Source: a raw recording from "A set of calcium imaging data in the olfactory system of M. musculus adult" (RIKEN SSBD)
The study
In vivo two-photon calcium imaging of the adult mouse olfactory system, from sensory neurons to mitral/tufted cells, comparing activity during nasal airflow and during odors at several dilutions.

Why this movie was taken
It is one recording of many, in a series with odor trials. A living, tracheotomized mouse is imaged in the olfactory bulb; GCaMP3 (brighter when calcium rises) is in mitral/tufted cells, probably their dendrites in glomeruli (inferred). The odor is triethylamine 1:100 (dilution inferred from the file name), with artificial sniffing, one cycle per 0.6 s (inferred). Stimulus times are not recorded; odor onset at about 55 s is inferred from sampled trials of this series. Both panels show the same 509 x 509 µm field. Left: fluorescence in gray. Right: dF/F against the mean of 48-53 s; black no change, red, yellow, white increasing (+30, +80, +150% or more), blue and cyan decreasing (-25, -50%). 88 frames, 0.429 s apart (3-frame running mean), cover 39.9-77.3 s of an 81 s recording. No motion or bleaching correction; sniffs are not resolved, and fast flicker or banding may be aliasing.

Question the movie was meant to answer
Does the calcium signal change around the inferred odor time, where in the field, in which direction, and for how long?

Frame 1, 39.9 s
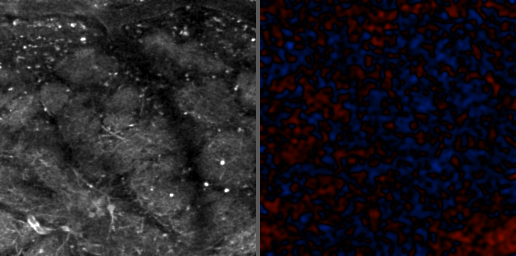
The field is a plane through the glomerular layer of the olfactory bulb. Mitral and tufted cells fill rounded glomeruli here with GCaMP3-bearing dendritic tufts, which appear as hazy neuropil domains roughly 60-120 µm across. Dark lanes between them are probably blood vessels, their shadows, and unlabelled periglomerular cells. A few brighter branching processes and a soma-like body are probably dendrites and a superficial tufted cell; the compact bright spots may be autofluorescent.

In the mouse bulb generally, sensory neurons expressing the same odorant receptor converge on a given glomerulus and release glutamate onto these tufts. Depolarization admits calcium and brightens GCaMP3, while periglomerular and other interneurons can inhibit the same cells. An odor can therefore excite some glomeruli and suppress others. Triethylamine, a volatile amine, will test which ones change; because artificial sniffing drives nasal airflow, airflow alone may already contribute to the baseline.

About 15 s before the inferred odor onset, the mitral/tufted population is near its reference level. Weak rises and falls are mixed in a fine mosaic that mostly ignores glomerular borders, as noise would. One broader patch, at the field's edge beyond the large glomeruli, sits slightly above reference, perhaps from ongoing airflow-driven or spontaneous activity, though slow tissue drift is equally possible.

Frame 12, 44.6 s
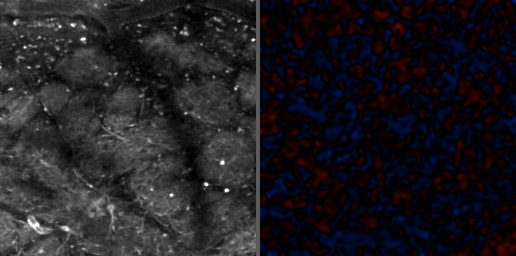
The glomerular population stays at its resting level through these 5 s, but one small cell fires a brief burst. The compact body beside the brightest looped process rises about 13% above reference around 42.0 s and is back by 43.3 s, then rises a little again from 44.2 s. A superficial tufted cell admitting calcium during spontaneous spiking would fit. Around 42.5 s GCaMP3 also brightens by 1-4% over several glomeruli and the tissue between them, mostly gone within about a second. It crosses glomerular borders, so I would not count it as a response; tissue pulsation or a small focus shift explains it equally well.

The edge patch noted earlier does not drift one way. It dips to reference by 40.8 s and flickers up by about 4% near 41.6, 43.1 and 44.6 s, roughly every 1.5 s. A 0.6 s artificial sniff sampled at this frame rate should alias to that period, so airflow alone may already be driving the tufts at that edge. A convincing odor response should outlast these fluctuations and respect glomerular boundaries.

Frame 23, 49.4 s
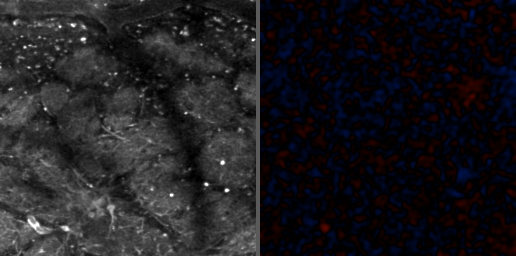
One small cell, or a bright stretch of dendrite, probably fires a brief burst while the glomerular population stays near rest. The compact body beside the brightest looped process shows no clear rise at 47.6 s, brightens at 48.5 s, with the signal extending along its process, and is fading by 49.4 s. A superficial tufted cell admitting calcium during spontaneous or airflow-driven spiking would fit. The brighter neighbouring process does not change alike, so tissue movement is less likely, though not excluded.

Weak fluctuations also appear at glomerular scale. The edge glomerulus rises slightly around 46.3-46.8 s, then relaxes. Part of the large glomerulus beside it dips at 47.6 s and is mildly raised at 49.4 s. These may be uncoordinated ongoing tuft activity, but they barely exceed the noise.

None is sustained, and all precede the inferred odor. From 48 s the frames belong to their own reference, which partly explains the quieter mosaic.

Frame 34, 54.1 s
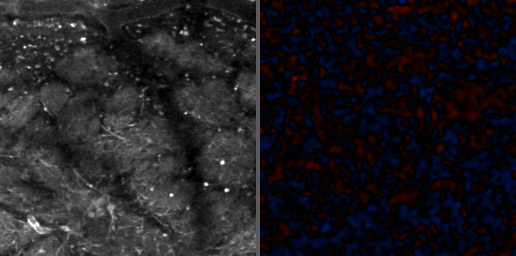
The mitral/tufted population is still at rest just before the inferred odor onset, but one large glomerulus seems to have a weak, wavering activity of its own. Part of its tuft is slightly raised at 49.4 s, dips below reference at 51.1-51.9 s, and rises again at 53.2 s, weakening and spreading by 54.1 s. With the dip at 47.6 s, that makes two rough cycles about 4 s apart. Spontaneous or airflow-driven sensory input shared by tufts of the same glomerulus would probably do this. A 0.6 s sniff sampled here should alias to about 1.5 s, so simple aliasing fits poorly, but noise and tissue movement remain possible.

The small cell beside the looped process is dimmer than reference at 51.1 s and unremarkable by 51.9 s. Since its burst raised its own reference, this is probably calcium returning to rest, not inhibition.

The slightly coarser mosaic after 53 s is expected outside the reference window, so nothing here yet qualifies as an odor response.

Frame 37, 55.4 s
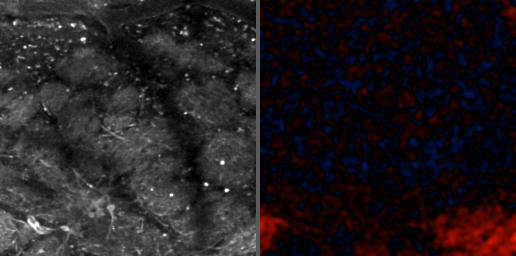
The first odor response probably begins here: mitral/tufted tufts in at least two separated glomerular regions, one in each near corner of the field, admit calcium abruptly and together. Both regions are near reference at 54.9 s, but by 55.4 s their GCaMP3 is up by roughly 12-18%, well above the earlier flicker. Neuropil between them, reached at the same point in the scan, rises only weakly, so the drive is stronger in some glomeruli. Sensory neurons whose receptors detect triethylamine probably release glutamate onto these tufts, depolarizing them and opening calcium channels. The timing fits the inferred odor onset, and such a regional jump is hard to explain by slow drift.

The larger area, about 150 µm across, spans a big glomerulus and the edge patch beyond it. Only glomeruli scanned late in the frame have risen, and those scanned earlier are still at reference. The response may therefore be starting everywhere at once, so these two regions need not lead. The running mean also blurs onset and lowers its amplitude.

The wavering large glomerulus has meanwhile relaxed, so its ongoing activity did not lead into this response.

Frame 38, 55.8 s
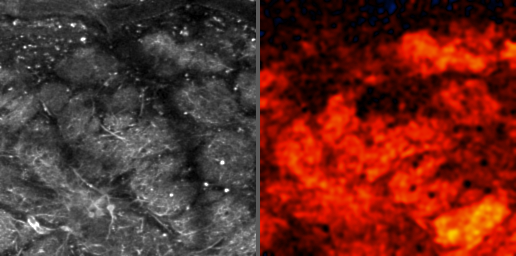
Within one frame interval, most of the mitral/tufted population has joined the odor response, and calcium is up by roughly 20-35% in many glomeruli. The large near-corner glomerulus is strongest, at about 50%, and an elongated glomerulus at the far side reaches about 35%. Triethylamine at 1:100 probably activates receptors of differing affinity, so many sensory inputs release glutamate together; excitation spreading between glomeruli could add to this.

The response is graded rather than uniform: two small round glomeruli stay within about 5% of reference, and the large one around a bright spot rises only about 13%. Weaker sensory input or periglomerular inhibition could explain these, but none is clearly suppressed. This patchiness argues against a global focus shift. The compact bright spots barely change, as expected of autofluorescence.

The earlier two-region onset now looks mainly due to scan order, since glomeruli scanned earlier in the frame have caught up.

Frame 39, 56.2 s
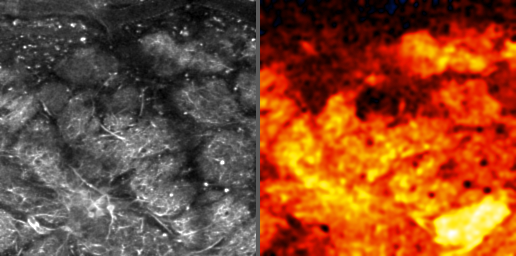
Mitral/tufted calcium is still climbing steeply, and the odor response now separates strongly from weakly driven glomeruli. The large near-corner glomerulus roughly doubles in brightness, to about 100% above reference on average and 125% in its brightest parts, while many others reach 50-65%. Its edge is sharp: tissue just outside rises only about half as much, as expected if sensory axons release glutamate within one glomerulus onto its own tufts. A thin process angling toward it also brightens by about 75%, probably the apical dendrite of a mitral or tufted cell carrying depolarization or spikes.

The large glomerulus around the bright spot has now reached about 35%, so its earlier weak rise was a slower or weaker response, not a failure to respond. One small round glomerulus near the middle still stays within 10% of reference, either lacking sensitive receptors or held down by local inhibition.

The three-frame mean spreads a sudden onset over about a second, so the true rise may be faster than this climb.

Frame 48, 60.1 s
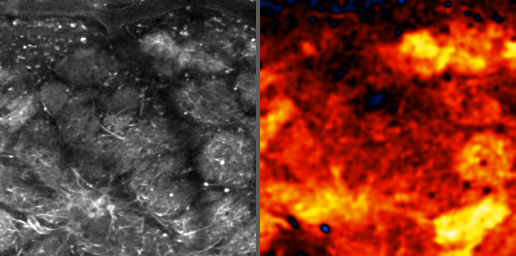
The mitral/tufted population peaks between 56.7 and 57.5 s, then splits into transient and sustained responders. Central glomeruli fall from roughly 60-70% to about 20% above reference by 60.1 s, while the near-corner glomerulus still holds about 85% after peaking near 130%, and the elongated far one about 60% after peaking near 90%. Slow GCaMP3 decay alone would not separate them like this, so sensory glutamate release probably continues in the strong ones. In the others, receptor adaptation, presynaptic inhibition of sensory terminals or periglomerular inhibition may cut the drive; odor offset is unrecorded.

The large glomerulus around the bright spot reaches about 80% by 57.1-57.5 s and stays well raised, so its response was delayed, not weak.

One cell does the opposite. The compact body beside the looped process, which burst before the odor, falls below reference from about 57.5 s and is 13% down by 60.1 s, almost vanishing into the bright neuropil. The tissue has hardly moved, so this cell is probably inhibited and loses its spontaneous spiking. The small round glomerulus also slips just below reference, by about 3%, as neighbouring signal contaminating its neuropil fades; a weakened sensory input or lateral inhibition could do this.

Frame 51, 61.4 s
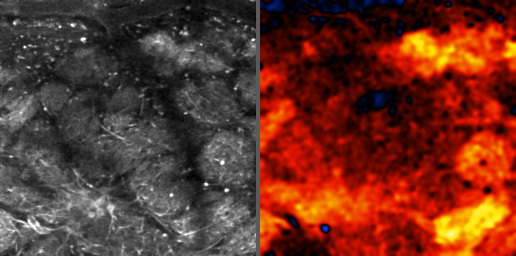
The mitral/tufted population keeps separating into sustained and fading responders. Central glomeruli relax smoothly from roughly 20% to 11% above reference, while the near-corner glomerulus eases only from about 85% to 70% and the elongated far one stays near 55-65%. The tufts around the branching cells and the large glomerulus around the bright spot decline moderately but remain at about 40-45%. Shared bleaching or a uniform offset cannot easily produce such different time courses. Sensory glutamate release probably persists onto the strongest tufts, while weaker inputs have adapted or been inhibited, or their calcium is simply clearing. The process angling into the near-corner glomerulus also stays raised, as expected of a dendrite still driven from that tuft.

The compact body sinks further, to about 16% below reference, so its silence outlasts the first burst of excitation, as sustained inhibition would. The small glomerulus stays about 3-5% below. Periglomerular or short-axon-cell inhibition could hold it there. In other mouse bulbs, however, such suppression of tuft calcium usually comes with reduced glutamate input (PMC8059884), so a silenced sensory input is at least as likely. The thin process beside it has returned to near reference.

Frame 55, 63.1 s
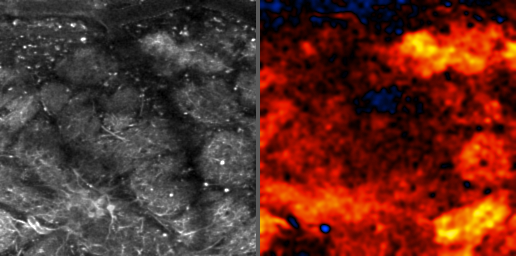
The mitral/tufted population is slowly relaxing, and no new glomerulus joins the response. Central tufts fall to roughly 8-15% above reference, and the large glomerulus around the bright spot drops from about 42% to 33%. The tufts around the branching cells and at the side edge weaken similarly. The near-corner and elongated far glomeruli still average about 50-60%, with brightest parts near 70-75%, so even the strongest responders are edging down. A fall this gradual, without a sudden collapse, suggests that sensory glutamate release is waning through adaptation or presynaptic inhibition. An abrupt loss of all drive fits less well, since GCaMP3 should then decay faster.

The compact body reaches about 20% below reference, its lowest so far, while nearly every tuft around it is still raised. Its inhibition therefore does not fade in step with the excitation. The small glomerulus stays about 5% below reference without clearly deepening.

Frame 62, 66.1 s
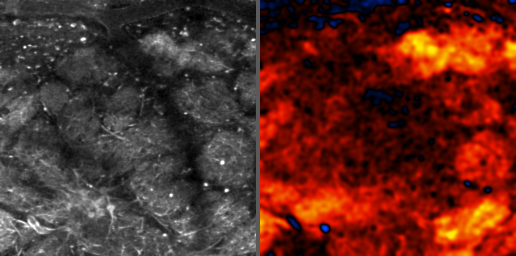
Two inhibited elements now part company: the small suppressed glomerulus drifts back to within about 2% of reference, while the compact body stays about 20% down. Nearby central tufts keep drifting toward reference from above, so a uniform brightening cannot explain the glomerulus's recovery. Its sensory input may be returning or periglomerular inhibition easing, but the change is only a few percent. The cell's unbroken silence means whatever restrains it has not lifted.

The large glomerulus around the bright spot eases further, to about 26% above reference. The near-corner glomerulus slips to about 50%, and the elongated far one holds near 50-55%, some 11 s after response onset. This lasts much longer than GCaMP3 decay alone should allow. Both also wobble by several percent about every 1.5 s, the period to which a 0.6 s sniff should alias here, whereas the central tufts hardly do. Their sensory axons therefore probably still release glutamate with each artificial sniff. No clear odor-off collapse appears.

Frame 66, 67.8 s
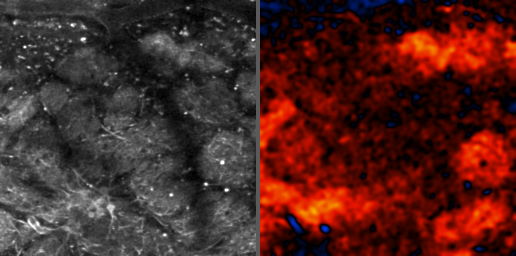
The strongest sensory drive now seems to be dropping away while a few other glomeruli gain calcium, so the mitral/tufted population is being reshuffled rather than simply relaxing. The near-corner glomerulus eases to about 40% above reference by 67.4 s, then falls to about 25% by 67.8 s. The elongated far one drops from about 45% to 34%, and the glomerulus between it and the bright-spot glomerulus loses nearly all of its 15% rise.

In the same frame, the bright-spot glomerulus and the tufts at the opposite side edge rise by about 5%, from just over 20%. The strip of tufts beside the looped process merely holds, at about 45%, and the rest of the branching-cell tufts begin to fall. Opposite changes argue against bleaching or a uniform offset, though a tilted focus shift is possible.

Odor offset would fit: the best-driven inputs lose glutamate release, while other tufts are released from inhibition or receive an off-response. Offset is unrecorded, and the new rises must persist to count. The small suppressed glomerulus now climbs to about 8% above reference, as if released. The compact body is still about 17% down.

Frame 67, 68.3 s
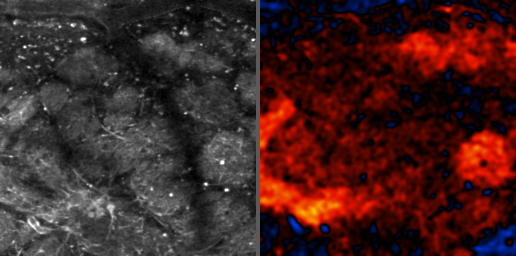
The strongest mitral/tufted response is now collapsing: calcium in the near-corner glomerulus falls from about 25% to 8% above reference, having held about 40% until 67.4 s. Most of its excess is lost in under a second, and the running mean may be softening a sharper drop. The edge patch beyond it, a separate tuft area with its own border, goes further, to about 8% below reference. The corner glomerulus on the opposite side loses all of its 25% too. Abrupt loss of sensory glutamate release, followed by GCaMP3 decay, fits much better than slow adaptation, so odor offset near 67.5 s looks likely. The elongated far glomerulus also falls, but retains about 23%.

The bright-spot glomerulus gains a little more, to about 31%, the side-edge tufts hold near 26% and the strip beside the looped process near 48%. The small central glomerulus reaches about 11%. This supports release from inhibition or an off-response, though consecutive averaged frames share data. The dip at the edge could reflect loss of ongoing airflow-driven input or post-odor inhibition; a tilted focus shift remains possible.

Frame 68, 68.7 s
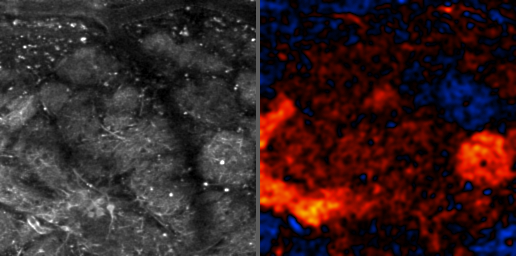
The odor-driven drive has now largely ended in the strongest mitral/tufted tufts, and one neighbouring glomerulus falls below its resting level. The elongated far glomerulus loses its remaining 23% and sits near reference, about a frame after the near-corner one. This lag fits their scan order, and the three-frame mean stretches both falls, so odor offset near 67.5 s remains the likeliest cause.

The glomerulus between the far and bright-spot ones now drops about 7-10% below reference across its whole area, turning the earlier scattered patches into a coherent dip. Loss of ongoing airflow-driven input, or inhibition outlasting the odor, would explain this. Its sharp border with the still-raised bright-spot glomerulus argues against bleaching or a general focus shift.

The small round central glomerulus that was slightly suppressed rises to about 15%, probably rebounding. The bright-spot glomerulus holds near 32% and the strip beside the looped process near 46%, so an off-response looks likelier there, while the side-edge tufts begin to slip. The compact body returns almost to reference within a second or so, so its inhibition probably ended with the odor.

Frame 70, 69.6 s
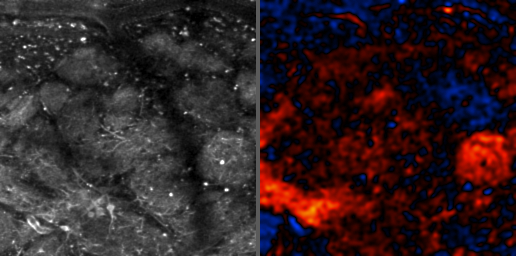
The late-gaining mitral/tufted tufts now lose calcium, while the suppressed glomerulus stays down and the previously silent cell becomes active. The side-edge tufts fall fastest, from about 23% above reference to 9% within a second. The bright-spot glomerulus and the strip beside the looped process ease to roughly 25% and 35%. These gains therefore look like a brief off-response or release from inhibition, with extra drive ending and GCaMP3 calcium clearing at different rates. Slower loss where the tufts stay raised probably means some residual input or depolarization.

The glomerulus between the far and bright-spot ones holds about 6-7% below reference, so its input has not returned. The small central glomerulus stays near 12-15%, supporting rebound.

The compact body crosses above reference at about 69 s and reaches 13%. After some 12 s of suppression, this looks like rebound firing as inhibition lifts. Thin paired rises and dips sharpen along the far border, because the tissue has begun to shift by about half a micrometre. A shift that small cannot produce the cell's rise.

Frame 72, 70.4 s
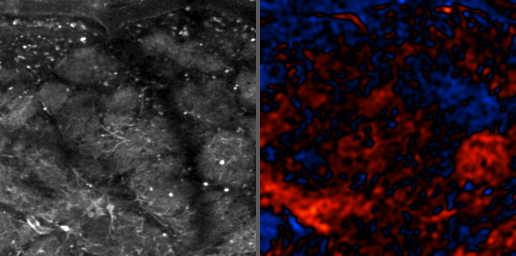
A superficial cell rebounds strongly while the late-responding tufts continue to lose their post-odor calcium. The compact body beside the looped process climbs from about 13% to 36% above reference and lights up with its process, well beyond its pre-odor bursts. A tufted cell held silent during the odor would fire like this once released; cells of the glomerular layer that respond at odor offset, and others inhibited during odor, are known in mouse (PMC3578271).

The strip of tufts beside the looped process eases to about 23%, the bright-spot glomerulus to about 16%, and the side-edge tufts and small central glomerulus also weaken. This smooth decline supports a brief off-response whose extra drive has ended, leaving GCaMP3 calcium to clear.

The glomerulus between the far and bright-spot ones remains about 6% below reference, so loss of airflow-driven input or prolonged inhibition still holds it down. The corner glomerulus beyond the looped process sits about 12% below. A shallower dip of about 3% appears between the side-edge tufts and the branching cells, beside a dark lane; it is small enough for a slight focus shift to explain. The edge patch in the near corner has meanwhile risen to about 8%.

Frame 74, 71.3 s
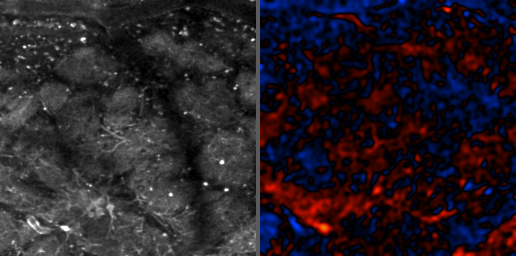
The bright-spot glomerulus completes a steady loss of its post-odor calcium, from about 16% above reference at 70.4 s to 9% at 70.9 s and 5% at 71.3 s. It has been losing several percent each frame since 69 s, so no new event is needed: extra drive ended earlier and GCaMP3 is clearing. The strip of tufts beside the looped process fades in the same way, to about 14%.

The compact body does the reverse, rising to about 47%, while the tufts around it dim. Its activity is therefore its own rather than spill from nearby neuropil, and rebound after inhibition remains the likeliest reading.

The suppressed glomerulus next to the bright-spot one is patchier, at about 4% below reference, so it may be starting to recover. The dip near the branching cells deepens only to about 6%, and neuropil beside the near-corner glomerulus sits about 6% below. These could be lingering inhibition or reduced airflow-driven input. Thin bright-dark pairs around fixed spots and processes show the tissue displaced by about a micrometre, so a focus shift could also contribute to such small dips.

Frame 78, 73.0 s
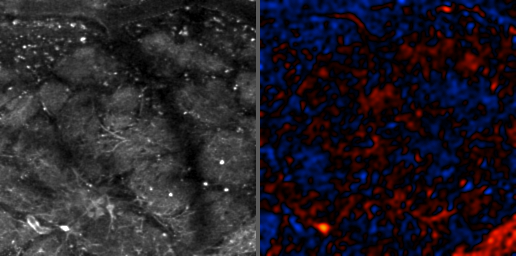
Most mitral/tufted tufts are finishing the post-odor phase, while the compact cell body peaks and the edge patch in the near corner gains calcium. The tufts around the branching cells decline smoothly to within 2-3% of reference, and the side-edge tufts and bright-spot glomerulus return to it. Extra drive has probably ended there, leaving GCaMP3 calcium to clear.

The compact body reaches about 58% at 72.5 s and still holds above 50% at 73.0 s, its brightest of the recording. The tissue is displaced by only about a micrometre, which could mimic a change of about 5% there, so this is a real calcium rise, probably prolonged firing after release from inhibition.

The large near-corner glomerulus stays at reference. It is the separate edge patch beyond it that rises, to about 15-20%, after dipping at odor offset. Renewed airflow-driven input or rebound excitation could do this.

The small central glomerulus holds about 8-10%, so its rebound outlasts the other late gains. The dips beside the bright-spot glomerulus and near the branching cells persist at about 4-7%, as reduced input or lingering inhibition might.

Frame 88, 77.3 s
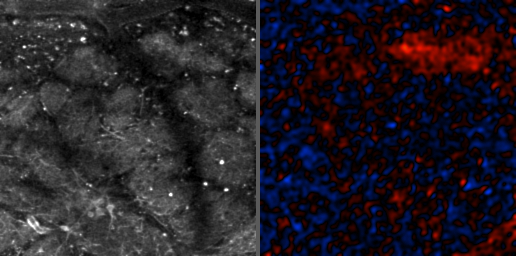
The elongated far glomerulus regains some mitral/tufted calcium in two small pulses, although the odor response has otherwise ended. GCaMP3 there rises from about 4% to 12% above reference by 73.9 s, eases to about 5% by 76.4 s, then climbs to about 13% by 77.3 s. Both rises fill that glomerulus and stop at its border, so recurring tuft excitation, spontaneous or airflow-driven, is more likely than a focus shift. The pulses are about 3.4 s apart, close to the pre-odor waver and too slow for simple sniff aliasing.

The edge patch in the near corner stays near 15-20% until 75 s, flickers, and is down to about 4% at 77.3 s, while the large near-corner glomerulus remains at reference. The small central glomerulus returns to near reference. The dip beside the bright-spot glomerulus lasts until about 77 s, then mostly disappears, as if airflow drive returns or inhibition lifts.

The compact body dims in place, from above 50% to reference by 75.2 s, then brightens briefly again to about 12% at 76.4 s. Its rebound has ended, and it probably resumes the kind of spontaneous bursts it made before the odor.

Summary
In each glomerulus, sensory axons release glutamate onto mitral/tufted tufts, whose calcium entry brightens GCaMP3, while periglomerular cells can restrain both partners. From 39.9 to 54.9 s the tufts stayed near rest, with weak wavering in one large glomerulus and brief bursts in a small cell body. At about 55.4 s calcium jumped, and by 55.8 s most glomeruli had joined. It peaked between 56.7 and 57.5 s, with the near-corner glomerulus more than doubling in brightness. Central glomeruli relaxed within seconds, while the near-corner and elongated far glomeruli still held about 40-45% at 67.4 s. The small cell body did the opposite: it fell about 20% below rest during the odor, then rebounded to nearly 60% above by 72.5 s. One small glomerulus slipped slightly below rest from about 60 to 66 s. Between 67.8 and 68.7 s the strongest responders collapsed, probably at odor offset. The bright-spot glomerulus and, briefly, the side-edge tufts gained calcium, tufts beside the looped process held theirs, and one glomerulus dipped. Most late gains faded by 73 s; an edge patch and the far glomerulus then showed weak renewed activity.

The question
The movie answers this clearly for excitation and partly for decreases and cause. Mitral/tufted calcium rises at the inferred odor time: it is near reference at 54.9 s, up at 55.4 s and widespread at 55.8 s. The rise covers most glomeruli, strongest in the near-corner and elongated far ones. It lasts a few seconds centrally and about 12 s in those two (63.1 s shows the split), with late gains to about 73 s. Decreases are local: the compact cell body falls about 20% (63.1 s), one small glomerulus about 5% during the response, and the glomerulus beside the bright-spot one about 7% after it (69.6 s). Two other triethylamine recordings of the same field show the same onset within about a frame, the same collapse near 67.5 s and the same decreases, so chance or tissue movement is unlikely. Without recorded stimulus times or a blank trial, attribution to triethylamine rather than to the switch of airflow remains inferred.

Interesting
1. The compact cell body bursts before the odor, is silenced throughout it and rebounds afterward, in this and two other recordings. I am confident in the sign changes. Inhibition by periglomerular or short-axon cells, then rebound, would explain them, and inhibited and odor-off cells are known in this layer (PMC3578271). Electrical recording from the cell with local GABA receptor block would test it.

2. The bright-spot glomerulus gains calcium, from about 22% to 32%, just as the strongest responders collapse, while its neighbour drops below rest. I am fairly confident in the opposite changes, but not in the mechanism: disinhibition, an odor-off response or changed sensory input. Suppressed tuft calcium usually accompanies suppressed glutamate input in other recordings (PMC8059884). Imaging sensory terminals or glutamate while varying odor duration would separate input from circuit effects.

3. The strongest, sustained glomeruli wobble about every 1.5 s during the odor, as aliased 0.6 s sniffs would, and the edge patch does so even before it. This suggests sniff-by-sniff sensory drive throughout the odor and airflow drive at the edge without it. Slower wavering, every 3-4 s in two glomeruli, is less certain, with so few cycles. Faster imaging with airflow stopped and respiration monitored would test both.

